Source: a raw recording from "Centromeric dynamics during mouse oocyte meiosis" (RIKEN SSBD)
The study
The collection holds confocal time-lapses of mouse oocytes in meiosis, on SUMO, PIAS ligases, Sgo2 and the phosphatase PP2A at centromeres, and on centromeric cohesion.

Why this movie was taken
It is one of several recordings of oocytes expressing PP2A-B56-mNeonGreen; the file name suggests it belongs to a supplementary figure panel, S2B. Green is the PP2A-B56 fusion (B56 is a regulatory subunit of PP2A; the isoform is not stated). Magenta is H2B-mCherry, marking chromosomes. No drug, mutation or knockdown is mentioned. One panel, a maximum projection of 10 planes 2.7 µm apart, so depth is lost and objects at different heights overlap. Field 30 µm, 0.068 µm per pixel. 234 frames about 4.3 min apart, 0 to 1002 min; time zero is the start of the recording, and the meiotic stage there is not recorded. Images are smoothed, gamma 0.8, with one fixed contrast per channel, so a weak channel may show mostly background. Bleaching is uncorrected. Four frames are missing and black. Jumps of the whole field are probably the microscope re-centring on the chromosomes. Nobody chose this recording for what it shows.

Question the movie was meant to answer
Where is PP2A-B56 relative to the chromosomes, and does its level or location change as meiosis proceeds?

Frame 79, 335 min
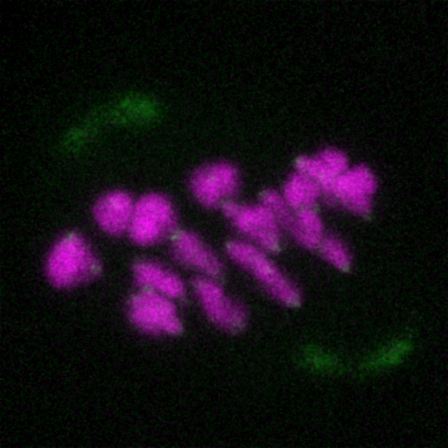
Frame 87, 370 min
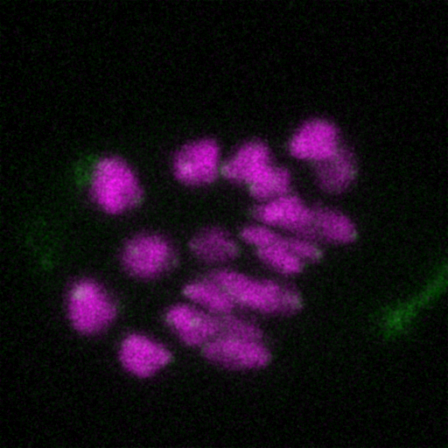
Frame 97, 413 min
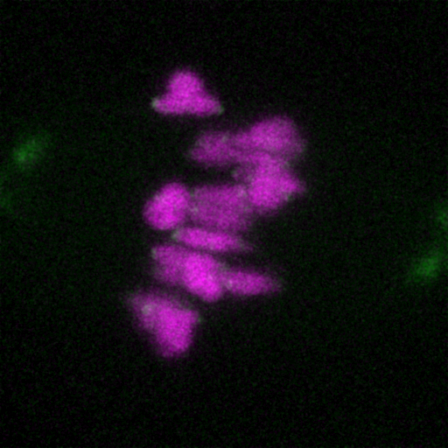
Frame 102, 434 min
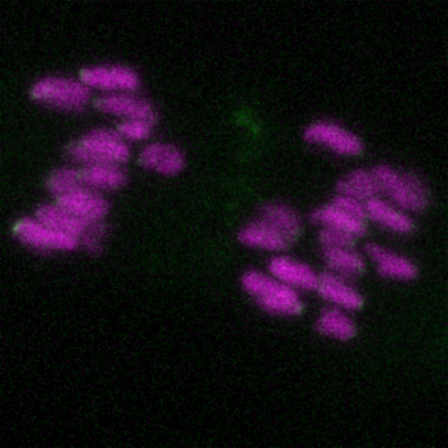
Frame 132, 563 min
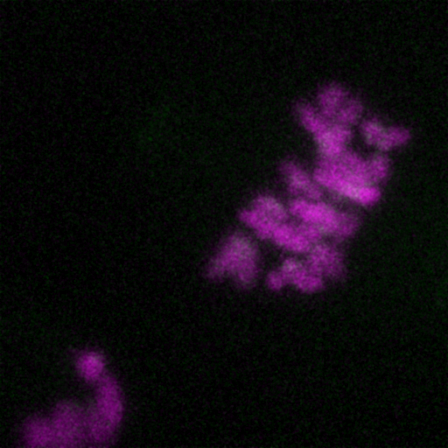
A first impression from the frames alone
The PP2A-B56 body is a hollow, cup-like fibrous shell and sits asymmetrically, unlike a simple midbody disc. Seen: it is mottled and fibrous at 456 min, a bright-edged cup at 486 min that opens toward the nearer chromosome set, and an oval with a bright rim, darker interior and inner strand at 542 min. The far set lies well away at 486 min. Established: oocyte midbodies are large, and a dome or cap arrangement of the mouse meiotic midbody has been described. Inference: PP2A-B56 may outline a cap or shell facing one daughter, which would give the egg and polar-body sides different phosphatase exposure. Viewing angle and projection could turn a ring or disc into these outlines.

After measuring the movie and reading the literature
Bowl-like phosphatase patch in dividing mouse oocytes
In four of four mouse oocytes a tagged phosphatase subunit gathered, after the first division, in the presumed bridge to the discarded polar body, and it looked curved rather than round and solid, resembling a midbody cap already described with other proteins.

Three tests that the finding needs could not be run: z planes, tubulin and membrane labels, and co-imaging with a cap marker. Shape in three dimensions, placement in the cap, and any effect on egg or polar body are therefore untested.

In four of four oocytes PP2A-B56-mNeonGreen appears as foci across the gap between the separating chromosomes and condenses into one very bright body about 6-7 µm across. Origin and position make this presumably the meiotic midbody.

The first reader's cup is partly confirmed; the hollow shell is not. In L10 a bright crescent bows at frames 116-126 and survives where at most 2% of pixels are clipped. The centre is dimmer than the rim only in some frames. In three of four oocytes, all others than L10, the body is at times a band about 7 µm wide and 2-3 µm thick, which rules out a closed shell there. It is not fixed near one set: it is nearer first the presumed polar-body chromosomes, then the egg's, then well away from the egg plate.

The crescent's convex side faces the presumed polar-body set in nine of nine L10 frames 116-124, though its angle to the nearest egg chromosomes is poor in 120, 125 and 126. L2 and L3 point away from the egg plate in some frames; L9 is oblique. Narrow bowed views come from two of four oocytes. Only L2 frame 94 is unclipped and uncut; L3 107-108 are 28-32% clipped. The brightness-centroid test disagreed in L3. Maximum projection of a tilted flat ring, brighter on one side, could give most crescents, and I leave this at about 25% against 65% for a shallow bowl.

Flattening is suggested in two of four oocytes (L3, L9), with saturation in L3 and exceptions in L9. L10 still looks curved about 100 minutes after separation, so the course over time is not established.

The nearest known work is the mouse oocyte midbody cap that bulges towards the polar body, shown with MKLP1 and RACGAP1 (PMC10654508). B56 binds phosphorylated RACGAP1 (PMC5586252), and KIF4A with B56 acts at the central spindle. B56 in the midbody is thus expected. What I did not find in print is B56 in a curved midbody body in oocytes. It may instead line the socket-shaped arms or core, as MKLP2 and PRC1 sometimes look concave too, and a few frames hint at two parallel bands. The source paper was not found, so its own treatment is unknown. B56 with MKLP1 and PRC1 in z stacks at early telophase I would decide.

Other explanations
1. TILTED FLAT DISC OR RING, BRIGHTER ON ONE SIDE. For: maximum projection with 2.7 µm planes can turn this into a crescent or even a bowed band; L10 itself offers no edge-on view; L3 107-108 have dim fill beside the bright arc and are 3.3-3.7 µm wide; L9 126-130 are nearly flat. Against: L2 94 is narrow and bowed without clipping, and the bright side agrees in direction in 3 of 4 oocytes. About 25%; not excluded.

2. CLOSED HOLLOW SHELL. Against: 2.1-2.9 µm thick edge-on against 7 µm wide in 3 of 4 oocytes, core/rim often at or above 0.9. Under 5%.

3. B56 ON SOCKET-SHAPED ARMS OR CORE (MKLP2/PRC1/KIF4A-like), not the cap. This concerns placement and is compatible with a bowl. For: MKLP2 and PRC1 'sometimes had concave staining patterns on the PB side'; KIF4A binds B56 at the central spindle; faint parallel bands in L9 109, L9 130 and L3 106. About as likely as the cap.

4. SATURATION OR BLEED-THROUGH as the whole cause. Against: crescent at L10 122-126 (at most 2% clipped) and L2 107-109 (0%); no matching chromosome signal of its own. Under 3%. Clipping does affect L3 and L2 95-97.

5. OVEREXPRESSION ARTEFACT: untested; expression level unknown.

6. DIFFERENT PHOSPHATASE EXPOSURE of egg and polar body: untested.

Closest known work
NEAREST: PMC10654508 (Nat Commun 2023; opened): mouse oocyte midbody cap bulging towards the polar body, with MKLP1 and RACGAP1, live with MKLP1-GFP; full by 1:00 and gone by 2:20 after anaphase onset. Same: species, division, midzone-to-body sequence, direction of bulge. Differs: protein; PP2A not mentioned in the parts read. LEFT AS NEW: B56 in a curved midbody body in oocytes, in 4 of 4 oocytes from one experiment.

PMC5586252 (Cell Discov 2017; opened by keyword): PP2A-B' (B56) binds Plk1-phosphorylated Cyk4/RACGAP1 of the midbody and disrupts Ect2 binding. No oocyte or cap in the passages returned.

PMC12357305 (review) and PMC7108865, opened by keyword: KIF4A-B56 at the central spindle. PMC7108865 cites Bastos 2014 (PMC4274259), which could not be opened.

PMC5268449 (Kif4 in mouse oocytes; opened by keyword): discusses a Kif4-PP2A link; no B56 midbody bowl in the passages returned.

PMC7072534 and PMC8967304: opened by keyword, no midbody text matched. PMC8013787: only yeast midzone passages.

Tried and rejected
Black frames (22, 23, 209, 224 in L10) lie outside the event. Core/rim ratio did not support hollowness consistently. Convex-hull deficit gave too little concavity to use (solidity mostly 0.92-0.97). Brightness centroid against cytoplasmic haze: mean difference 171° in L10 (resultant 0.72), -134° in L2 (0.86), 126° in L9 (0.58), and against the reading, -30° in L3 (0.39, 5 frames, offsets at most 0.14 µm, up to 44% clipped). Haze direction is unreliable in L10 before about 119. The ridge fit gives scattered directions in round views and does not tell a bowl from a one-sided tilted ring. No formal statistics over oocytes were run; n = 4.

